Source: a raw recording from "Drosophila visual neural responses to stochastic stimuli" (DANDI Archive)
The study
The authors alter ion channel expression in single cell types of the fly's motion-detection circuit, to ask how the timing of excitatory and inhibitory inputs sets the speed tuning of motion detection. The direction-selective T4 cells (light edges) receive excitation from Mi1 and Tm3 and inhibition from Mi4 and CT1.

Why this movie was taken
It is one of many recordings of Tm3 axons, collected to compare control flies with flies carrying RNAi against an ion channel (slowpoke or cacophony) in Tm3. This is a living female control fly, no manipulation listed. Two-photon imaging (930 nm) of the optic lobe; Tm3 axons express GCaMP6f, brighter when calcium rises. One grey panel, fixed contrast, scale not recorded. Visual stimuli were used in the session, but what was shown during this clip is not stored. The clip is an excerpt (raw frames 1781-2560 of 11369), four raw frames averaged per frame, about 0.31 s apart, 59.69 s in all; this assumes the stated 13 Hz, though a series header says 3 Hz. Averaging hides faster changes. Frames appear already motion-corrected, so black margins or jumps can occur; horizontal stripes or uniform flicker are probably stray stimulus light.

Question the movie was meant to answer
Does calcium in the Tm3 axons change over time during the visual-stimulus session, and if so where and how quickly?

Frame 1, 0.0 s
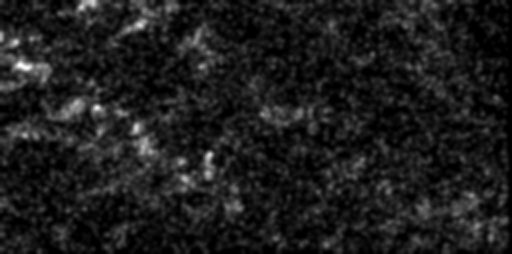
Tm3 neurons carry the light-increment signal into the fly's motion circuit. Each has dendrites in the outer medulla, where input comes largely from L1, and sends an axon inward to medulla layers 9-10, where its cholinergic terminals excite T4 dendrites. In earlier work, L1's glutamate was found to inhibit its targets, so when light dims L1's output, Tm3 depolarizes. Voltage-gated calcium channels, including cacophony, then let calcium into the terminals and trigger release, while the calcium-activated potassium channel slowpoke helps repolarize them. The size and duration of that calcium signal help set when excitation reaches T4 relative to inhibition from Mi4 and CT1. This control fly provides the unmanipulated reference: GCaMP6f will report whether, where and how quickly terminal calcium changes.

At this moment most axons look weakly active or at rest. A broken band of small, bright swellings, probably boutons, stands out on one side of the neuropil, while the opposite side, including the close-up, holds only faint clusters barely above noise. That difference need not mean more calcium, since indicator expression and how much of each axon lies in the focal plane also set brightness. One frame therefore gives only a starting level, against which later rises can be judged.

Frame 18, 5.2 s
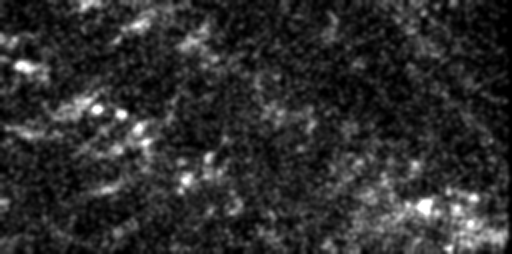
Calcium has risen sharply in Tm3 terminals across the field, the first clear response of the clip. The group that began faint stays flat until 4.3 s. Its bouton-like spots and the haze around them then climb to about four times their resting brightness by 5.2 s. The opposite bouton band gains roughly 60% and is already near that level at 4.9 s, and terminals in the middle neuropil brighten moderately, so the rise is shared and takes under a second.

The fast onset fits depolarization opening presynaptic calcium channels across many terminals at once, probably driven by a light increment, though the stimulus is unknown. The medulla maps visual space, so the uneven strength could mean that terminals viewing some places received more drive, although Tm3 processes do not line up strictly with single columns (PMC5435463). Differences in indicator level or starting calcium could also explain it. Stray light or a focus shift should not favour boutons while the straight processes nearby hardly brighten. The initial dimness of this group therefore probably reflected low calcium, not missing indicator.

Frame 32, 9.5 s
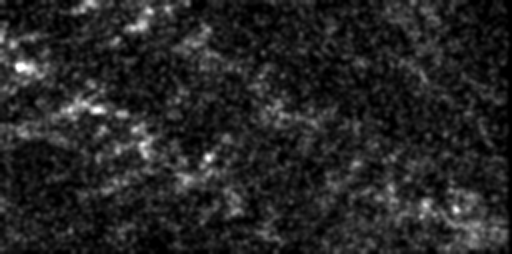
Calcium in the Tm3 terminals stays high for more than 4 s after the 5.2 s peak, and only now starts to fall. The strongly responding group eases from about four to about three times its resting level by 6.2 s. It then fluctuates around that plateau, with its largest bouton high again at 8.0 s and 8.9 s. The opposite band holds its raised level almost flat until 9.2 s. By 9.5 s the group has lost about a third of its brightness in one step, and the band has begun to dim.

GCaMP6f usually decays within about a second, so a plateau this long means continued or renewed calcium entry, perhaps from further light increments, rather than slow indicator decay. When the input stops, repolarization, partly through slowpoke, would close calcium channels while pumps and buffers clear the terminal.

Focus explains little of this, because the boutons keep their sites and the straight processes nearby stay nearly constant. Thin neurites that flicker between single frames are near the noise limit, so the ups and downs of one bouton within the plateau deserve caution.

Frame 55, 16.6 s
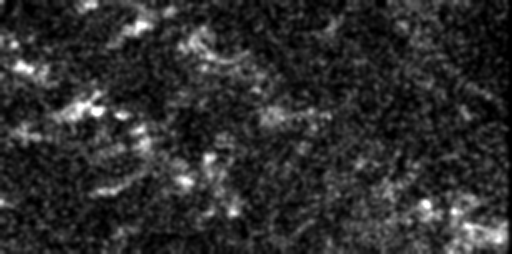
Tm3 terminals show a second calcium rise after about 5 s at rest. Calcium falls on both sides within about 0.6 s of 9.5 s, and the strongly responding group and the opposite band then stay at their resting levels until 14.5 s. At 14.8 s, one frame later, the group more than doubles and the band jumps by about half. Both remain raised at 16.6 s apart from a dip in the band at 15.4 s, and neurites and terminals between the two groups have also brightened.

Clearance and repolarization returned these terminals to a low, steady level, and a new depolarization then reopened their calcium channels nearly everywhere at once. The 10 s between onsets, near 4.9 and 14.8 s, together with two abrupt switches between high and low levels, suggests an outside drive such as a repeated light stimulus, but two events cannot establish a rhythm. The uneven recruitment may reflect different drive to each terminal.

The same boutons and neurites can be made out in the resting and active phases, so calcium, rather than new tissue entering focus, explains the rise.

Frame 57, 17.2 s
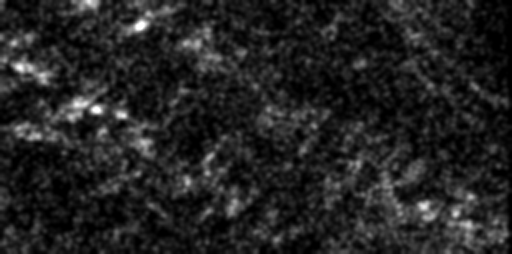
Calcium in the Tm3 terminals remains raised about 2.4 s after the second rise, with a modest drop at 17.2 s. The strongly responding group loses about a quarter of its brightness between 16.6 and 17.2 s, mostly in its haze and neighbouring processes, but is still more than twice its resting level. The opposite band changes less overall. The boutons nearest the middle of the neuropil weaken by about half, while the round bouton and its neighbour stay bright.

The pace would fit GCaMP6f following a brief pause in calcium entry, with channels closing while pumps and buffers begin to clear the terminal. The terminals that stay bright may still be receiving input, may clear calcium more slowly, or may simply hold more indicator.

Signal far above rest shows that the response has not ended. The drop also appears in the background between neurites, so a little less stray light or out-of-focus fluorescence may contribute, though neither explains the uneven dimming. A change this size over one or two frames is not yet a decline.

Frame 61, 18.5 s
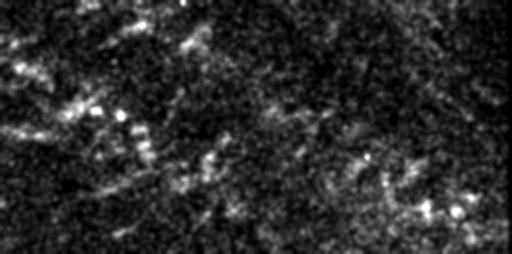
The Tm3 terminals hold raised calcium rather than returning to rest. In the strongly responding group, the main boutons persist at the same sites and strengthen steadily after 17.2 s, reaching nearly four times their resting level at 18.5 s, joined by a neighbouring bouton and nearby processes. The opposite band stays at about one and a half times its resting level, and a short chain of boutons along its inner edge is distinct.

Almost 4 s after the rise at 14.8 s, this again outlasts a single GCaMP6f decay. Continued or repeated depolarization, letting calcium channels reopen before pumps clear the terminals, would explain it, and would probably keep transmitter flowing to T4. The plateau resembles the first one in height and in the way it fluctuates, which suggests that the same kind of drive has returned.

The brightening at 18.5 s is not a third response. It is a one-frame peak on a plateau that was already high, shared by both groups and by the background between them, so a common input or a little stray light could add to it.

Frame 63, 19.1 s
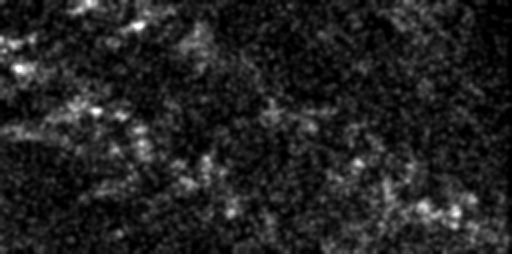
Calcium is falling in Tm3 terminals on both sides of the neuropil, about 4 s after the second rise began. The opposite band leads. The small bouton beside the round one loses most of its added brightness by 18.8 s, while the elongated process stays bright until then and fades by 19.1 s, when the band as a whole is only about 20% above rest. The round bouton dims less. In the strongly responding group, the main boutons weaken by 18.8 s and are dimmer at 19.1 s, yet the group is still well over twice its resting level.

A drop over 0.3-0.6 s fits GCaMP6f after depolarization ends, with pumps and buffers clearing each terminal at its own pace. Lower calcium would reduce release onto T4. The first response also gave way after more than 4 s, so this could be the end of a similar period of drive.

The background darkens slightly as well, so part of the shared drop could be stray light, but that cannot explain why one terminal fades before its neighbour. The surviving boutons show that the return to rest is incomplete.

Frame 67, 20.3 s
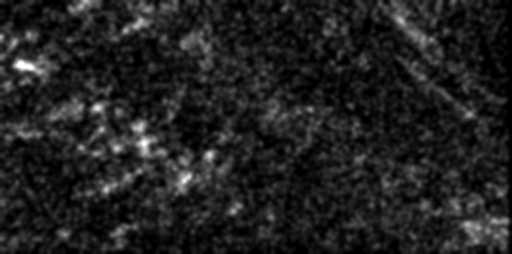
Calcium in the strongly responding Tm3 terminals returns to rest within about a second. The main boutons dim at 19.4 s, fall steeply by 19.7 s and are at their resting level by 20.0-20.3 s. That pace suits channel closure followed by pumps and buffers clearing the terminal, and it ends a response that lasted roughly 5 s, much like the first.

The opposite band also comes down, but less completely. Its round bouton and elongated process are near rest, while the inner-edge pair stays clearly above its resting level at 20.3 s. Those terminals may clear calcium more slowly or still receive some input.

Long, straight processes, probably axon shafts, stand out beside the group at 20.3 s, about twice as bright as usual. They were faintly present before, so this is not new tissue. A small movement could have sharpened them for a moment, but the group had already dimmed by 19.7-20.0 s, before they brightened, so movement does not explain the calcium fall.

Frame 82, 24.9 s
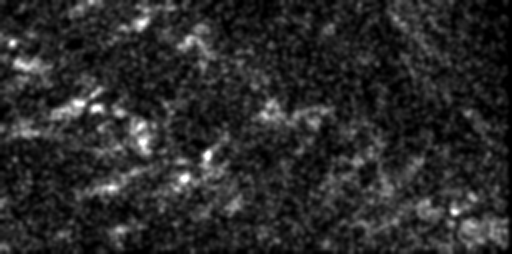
Calcium rises again across Tm3 terminals, a third onset. Both groups lie near their resting levels until 24.3 s, the opposite band after a slow decline consistent with clearance. At 24.6 s the band jumps by more than half and the strongly responding group brightens. By 24.9 s the group has roughly doubled, with spots and haze back at their earlier sites, and the middle neuropil between the groups shows a stronger branched cluster. The band reaches its level within one frame and the group needs two, an order also seen at the first onset.

A two-lobed bouton pair and its round neighbours brighten in the same places, as expected for calcium entry rather than new tissue moving into view. Onsets near 4.9, 14.8 and 24.6 s, separated by about 5 s of rest each time, strengthen the case for a drive repeating about every 10 s, perhaps a light stimulus switched on and off.

The group rises less steeply than at the second onset. Its terminals may receive weaker or later drive this time, or may have adapted. With only two bright frames so far, the rise still needs to persist.

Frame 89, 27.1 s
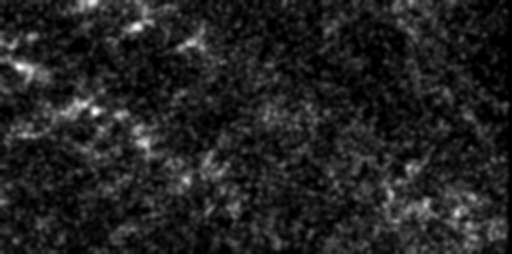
Calcium in the opposite band's Tm3 terminals peaks at 25.2 s and then settles onto a lower plateau, while the strongly responding group is still climbing. The inner-edge boutons, the elongated processes and the middle cluster are brightest at 25.2 s and lose a third or more of that brightness by 25.5-25.8 s. They do not return to rest: between 25.5 and 27.1 s the band stays about 20-50% above its quiet level, with a bounce at 26.5 s. The strongly responding group dips at 25.5 s, then reaches almost three times its resting level at 26.2 s and is still twice that level at 27.1 s.

The terminals keep their arrangement as they dim, so falling calcium explains the change. A strong initial burst of entry, followed by weaker continued entry, would give such a peak and plateau, and the different timing suggests that the two groups are driven at different moments, as terminals viewing different places could be.

Smaller single-frame changes, including the 26.5 s bounce, may be real renewed entry but lie close to the noise of one bouton.

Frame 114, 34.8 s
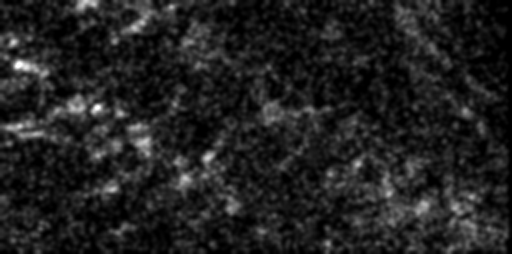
Calcium in the Tm3 terminals stays raised until 29.2 s, returns to rest, and then begins a fourth rise on the same 10 s schedule. The strongly responding group reaches its highest level of this response at 28.9 s, and the opposite band is still about 30-45% above rest between 28.3 and 28.6 s. Both then fall together over about 0.6-0.9 s and are at rest by 29.8 s, so the third response lasted close to 5 s, like the two before it. Such a shared, abrupt end suggests that the drive itself stopped and that calcium was then quickly cleared.

The terminals rest until 34.5 s, apart from a bright patch at the group's outer edge in a single frame at 32.3 s, which could be a brief local event or movement. At 34.8 s the group nearly doubles, with spots and haze returning, and several band boutons brighten at their earlier sites. Renewed depolarization reopening calcium channels, perhaps after a repeated light stimulus, would explain recovery on both sides. The band's gain is still small, so this onset remains tentative unless it persists.

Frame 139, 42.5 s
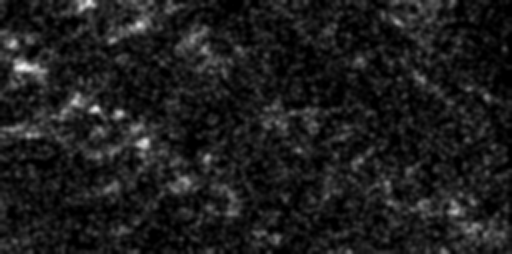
The fourth calcium rise develops into another response of nearly 5 s, after which Tm3 terminals on both sides return to rest. The opposite band peaks first, at 35.4-36.0 s, and then holds about 30-50% above its quiet level until 39.4 s. The strongly responding group stays at about two to three times its resting level, with its highest frames at 37.8 and 39.1 s. Both fall between 39.1 and 40.0 s and are flat from then on, the band as completely as the group.

The signal far outlasts one GCaMP6f decay, so calcium must have kept entering, or entered repeatedly, until the drive ended. Channels then closed and pumps and buffers cleared the terminals in under a second. The unequal timing of the peaks could mean different drive to the two sets of terminals, as expected if they view different parts of a changing stimulus. The bumps within the plateau, about 1-3 s apart, could reflect such changes.

At 42.5 s a few of the group's outer boutons reappear weakly. In one frame, ahead of the onset expected near 44.7 s, this is not yet a fifth response.

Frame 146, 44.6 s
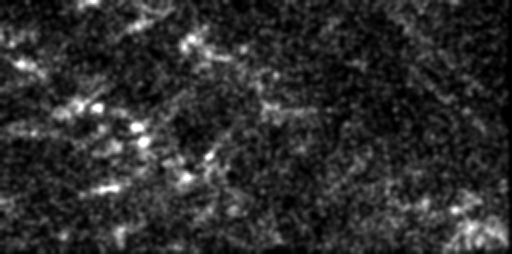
Calcium rises in Tm3 terminals on both sides of the neuropil, a fifth onset almost exactly when the earlier ones predicted. The weak boutons in the strongly responding group at 42.5 s fade by 43.1 s, so they were not an early start, and both groups stay at rest until 44.3 s. By 44.6 s the band's inner-edge pair, its elongated process and the middle cluster are all bright, and haze and spots return to the strongly responding group.

A rise within about 0.3 s across separate groups fits a shared depolarization opening calcium channels, and five onsets at nearly 10 s intervals, each after about 5 s of rest, favour a repeating drive, probably visual, over spontaneous activity. The band's outermost bouton, already bright, barely changes; it may hold more resting calcium or indicator, or lack this drive.

Faint forms of these boutons and of the oblique neurites were visible beforehand, so they have brightened in place rather than moved into view. The unchanged outermost bouton also argues against a general gain from focus or stray light. The rise still rests on one frame.

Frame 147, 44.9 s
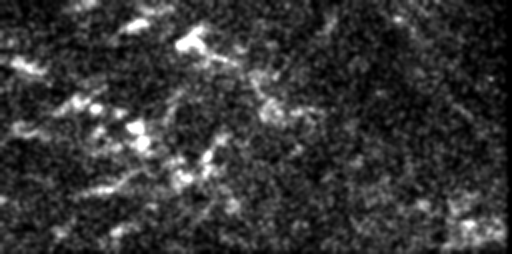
Calcium keeps rising in the opposite band and the middle neuropil, so the fifth onset now has a second frame behind it. The largest gain is in the branched middle cluster, where two separate boutons at 44.6 s become one intense, forked terminal about four times as bright as at rest, and the beaded neurite leading from it brightens too. The band's inner-edge pair and the boutons nearest the middle also strengthen at the same sites, making this the brightest moment of the band so far. Calcium entry is probably still outpacing clearance about 0.3 s after the rise appeared, as expected if depolarization continues, though GCaMP6f's own rise time adds some delay.

The strongly responding group does not join this increase: it eases slightly to about twice its resting level, well below the peaks of its earlier responses. Its Tm3 terminals may receive weaker or differently timed drive. The reversed balance between the two sides suggests that the stimulus differed in strength or position this time.

The background between neurites also peaks, so stray light or out-of-focus fluorescence adds a little everywhere. Display saturation makes the brightest terminals look larger and fused.

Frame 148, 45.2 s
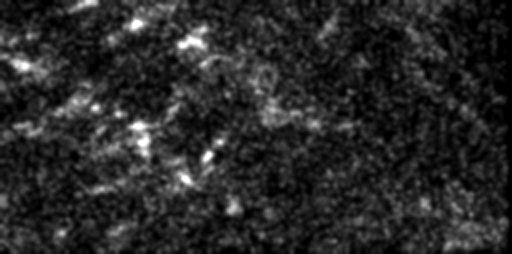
Calcium in the Tm3 terminals probably starts to fall, which puts the peak of this onset near 44.9 s. In the opposite band, the inner-edge pair dims at its earlier sites, the round bouton returns close to rest, and its neighbours and the elongated process weaken too. The forked middle terminal is smaller but still about three times its resting brightness. The strongly responding group loses its bright spot and much of its haze and is only slightly above rest. Channel closure followed by buffering and pumping could produce such a loss within 0.3 s, near the fast end of GCaMP6f decay. The third response also peaked shortly after its onset and then dropped, so a strong, brief burst of depolarization at the start of the drive is plausible.

The fall is uneven. A bouton nearer the middle stays bright, which suggests that terminals stop receiving input, or clear calcium, at different moments. In the third response the drop from the peak led to a plateau rather than to rest, so one dimmer frame does not yet show that this response is ending.

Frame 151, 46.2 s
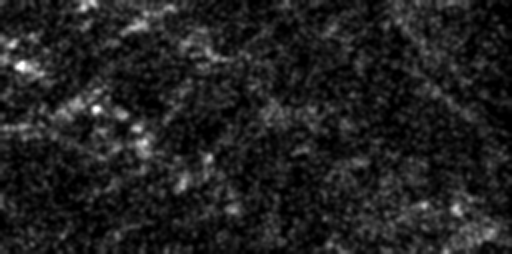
Calcium keeps falling from its peak in most of the Tm3 terminals that joined the fifth onset. The forked middle terminal drops to less than half its peak by 45.5 s and is at rest by 46.2 s, and the inner-edge pair and the bouton nearer the middle dim over the same time. A fast fall with a residual tail fits calcium channels closing and pumps and buffers clearing the terminals. The initial burst therefore lasts only about a second, sharper and briefer than the peaks of the earlier responses.

The response as a whole may not be over. The opposite band is still about 20% above rest at 46.2 s, and its round bouton recovers slightly. The strongly responding group, which had sunk almost to rest at 45.5 s, climbs back to well above it by 46.2 s as spots reappear at their usual sites. That opposite trend suggests that input is moving from one set of terminals to another, or that the group is being driven again, rather than a common end.

The band's outermost bouton stays bright throughout, consistent with more resting calcium or indicator.

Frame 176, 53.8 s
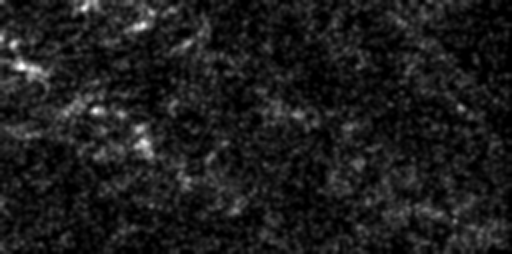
Calcium in the Tm3 terminals rises again and stays raised until 49.5 s, then falls quickly to rest. After a low point at 46.5 s, the opposite band is back to about one and a half times its quiet level at 47.1 s, led by its round bouton and inner-edge pair, and haze grows at the strongly responding group's outer edge. Both groups then fluctuate on a plateau, the group climbing to its highest level of this response at 49.5 s. Both drop by 49.8 s and are at rest by 50.2 s, where they remain through 53.8 s.

The fifth response therefore lasts about 5 s, like the earlier ones, with an initial burst followed by renewed or continued calcium entry. Its abrupt end on both sides suggests that the drive stopped and that pumps cleared the terminals in well under a second. The strongly responding group averages less than twice its resting level in this response, compared with about three times in the first, whereas its resting level has hardly changed. Adaptation or a different stimulus could explain the weaker response.

A one-frame brightening of the inner-edge pair at 53.8 s is not yet the sixth onset expected near 54.7 s.

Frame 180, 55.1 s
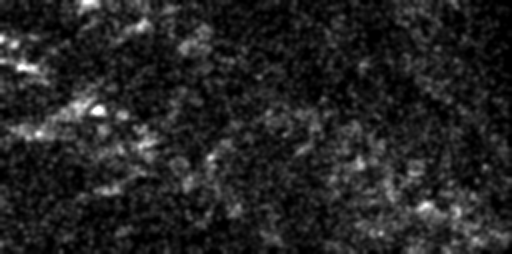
Calcium rises in the strongly responding group of Tm3 terminals, the sixth onset, close to the predicted 54.7 s. The group is at rest at 54.2 s and barely above it at 54.5 s. It doubles by 54.8 s as haze spreads, and a distinct bouton stands out by 55.1 s. This build-up over 0.6-0.9 s fits renewed depolarization opening calcium channels faster than pumps clear the terminals. Six onsets at nearly equal intervals make a repeating outside drive the likeliest explanation.

The opposite band responds unevenly. Its round bouton, at rest until 54.8 s, brightens sharply by 55.1 s beside a stronger elongated process, and the oblique neurite below the band becomes clear. The inner-edge pair and the middle cluster gain little so far. Terminals viewing different places may receive drive at different moments, and this band, which led at the fifth onset, now rises no earlier than the other group.

The oblique neurite also brightened at the earlier onsets, so its appearance is better explained by calcium than by a change of focus. With the brightest signal in only one frame, the onset still needs to persist.

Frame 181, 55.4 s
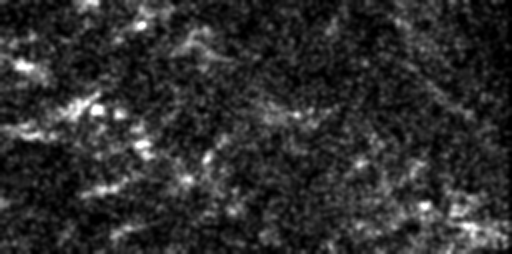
Calcium rises across more of the opposite band, giving the sixth onset a second frame. The inner-edge pair, which had gained little at 55.1 s, goes from a modest signal to two bright boutons within about 0.3 s, and the small bouton beside the round one brightens at its earlier site. The round bouton stays bright and the boutons nearest the middle strengthen. In the strongly responding group, the main bouton persists while signal at the outer edge nearly doubles, taking the group to about three times its resting level. Continued depolarization would keep calcium entering faster than pumps remove it. The pair's lag could reflect later drive to those terminals, but one frame interval cannot establish that.

The oblique neurite below the band and other fine processes brighten along with the boutons, as they did at earlier onsets, so calcium probably rises in the thin processes as well. The background between neurites is also a little brighter, and stray light or out-of-focus fluorescence may inflate every bouton slightly. The shared onset is therefore better supported than the exact size of any bouton's rise.

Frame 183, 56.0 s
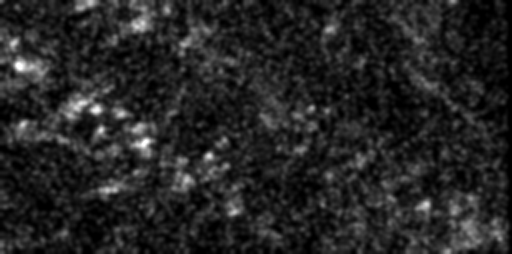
Calcium in many Tm3 terminals passes its sixth peak and eases toward a plateau, about a second after the first signs of the rise. The strongly responding group weakens first: its outer-edge signal fades by 56.0 s, leaving one main bouton and diffuse haze, but the group as a whole is still about twice its resting level. The opposite band holds longer. Its inner-edge pair, the small bouton beside the round one and the bouton nearer the middle are still bright at 55.7 s, and then the round bouton, elongated process and middle-side bouton dim. At 56.0 s the band is still about one and a half times its resting level.

A strong initial calcium entry followed by weaker continued entry would fit, with the first burst perhaps ending later in the band. Similar peaks at the third and fifth onsets gave way to plateaus lasting until about 5 s after onset, so this is probably not the end of the response.

The inner-edge pair and outermost bouton remain bright, as expected if some terminals still receive input or hold more indicator.

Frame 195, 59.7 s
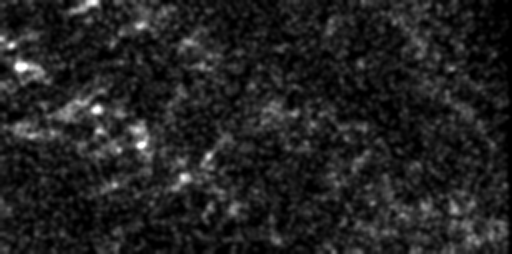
Calcium in the Tm3 terminals holds a fluctuating plateau after the sixth peak, and may just be starting to fall when the clip ends. The opposite band stays about one and a half times its resting level from 56.0 to 59.1 s. Its round bouton is bright at 57.2 s, dimmer at 58.2-58.8 s and bright again at 59.1 s, while the inner-edge pair's main bouton hardly changes. The strongly responding group swings between about one and a half and three times rest, then loses a third of its signal between 59.1 and 59.7 s. Renewed or continued calcium entry explains a level this long after onset. The late drop comes when the earlier responses ended, about 5 s after onset, but the clip stops before it can be confirmed.

Across the clip, calcium rises within about a second, roughly every 10 s, stays raised for nearly 5 s and returns to rest within about a second. A repeating visual drive is likely but unproven without the stimulus record. Boutons keep their places throughout, so brain movement contributes little to these phases, though single-bouton rebounds remain uncertain.

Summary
Tm3 neurons report light increments. When L1's inhibitory glutamate release falls, Tm3 depolarizes, presynaptic calcium channels open, and cholinergic terminals excite T4. Potassium channels such as slowpoke help repolarize them while pumps and buffers clear calcium. GCaMP6f reports the calcium step.

In this control fly, terminal calcium switched between two states: about 5 s raised, then about 5 s at rest. Six rises began near 4.9, 14.8, 24.6, 34.8, 44.6 and 54.8 s, each taking about 0.3-1 s. The raised state was a fluctuating plateau, sometimes with an early peak, as at 25.2 and 44.9 s. The first five responses ended within about a second, near 9.5-10.2, 19.1-20.0, 29.2-29.8, 39.4-40.0 and 49.5-50.2 s. The sixth was only beginning to fall at 59.7 s.

One group of terminals averaged about two to three times its resting brightness when active. The opposite band had a higher floor and rose by about 30-60%. The middle cluster also responded, most strongly at 44.9 s.

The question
Answered for this clip: yes. Calcium in Tm3 axons changes over time on both sides of the neuropil and in the middle cluster, rising in under a second, lasting nearly 5 s and clearing in about a second. The best evidence is boutons brightening at unchanged sites: 4.3 to 5.2 s, 14.5 to 14.8 s, and 44.3 to 44.9 s. The same boutons and neurites are present in the resting and active phases, and straight processes near the responding group keep almost the same brightness, so focus shifts do not explain the cycle. The background between neurites brightens slightly too, so some stray light or out-of-focus fluorescence is possible, but it is small beside the bouton changes.

The regular on-off timing points to the visual stimulus. A second control fly in the dataset shows much the same 5 s up, 5 s down pattern, though another is less regular. What was shown remains unknown. All times assume 13 Hz; at 3 Hz they would be over four times longer. Changes of one bouton in one frame are close to the noise, and a single control clip cannot show a channel's effect.

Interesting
1. Terminals differ in baseline and gain. The band's outermost bouton stayed bright throughout and rose only about 7% on average, while the strongly responding group nearly vanished between responses. This could mean higher resting calcium, more indicator, or different drive from visual space. The difference is clear; its cause is not. Test with a co-expressed red reference protein and receptive-field mapping of each bouton.

2. Each response lasted several times longer than a single GCaMP6f decay and stayed close to its early level. In electrical recordings the steady part of Mi1 and Tm3 responses is only 10-20% of the transient peak (PMC5737883), so repeated increments from a changing stimulus may sustain calcium better than constant light would, prolonging excitation of T4. Sure of the persistence, unsure of the cause. Test with single flashes and flicker of known duration, faster imaging, and an acetylcholine sensor on T4 dendrites.

3. The strongly responding group weakened, from about three times rest in the first response to about twice in the last two, while the band showed no steady decline. In the fifth response the balance reversed: the middle cluster reached four times rest as the group managed about two. Adaptation or a stimulus that differs from trial to trial could explain this, with bleaching a smaller possibility because the group's resting level fell only slightly. The decline is clear, its cause a guess. Test by repeating identical stimuli and mapping which places each terminal sees.

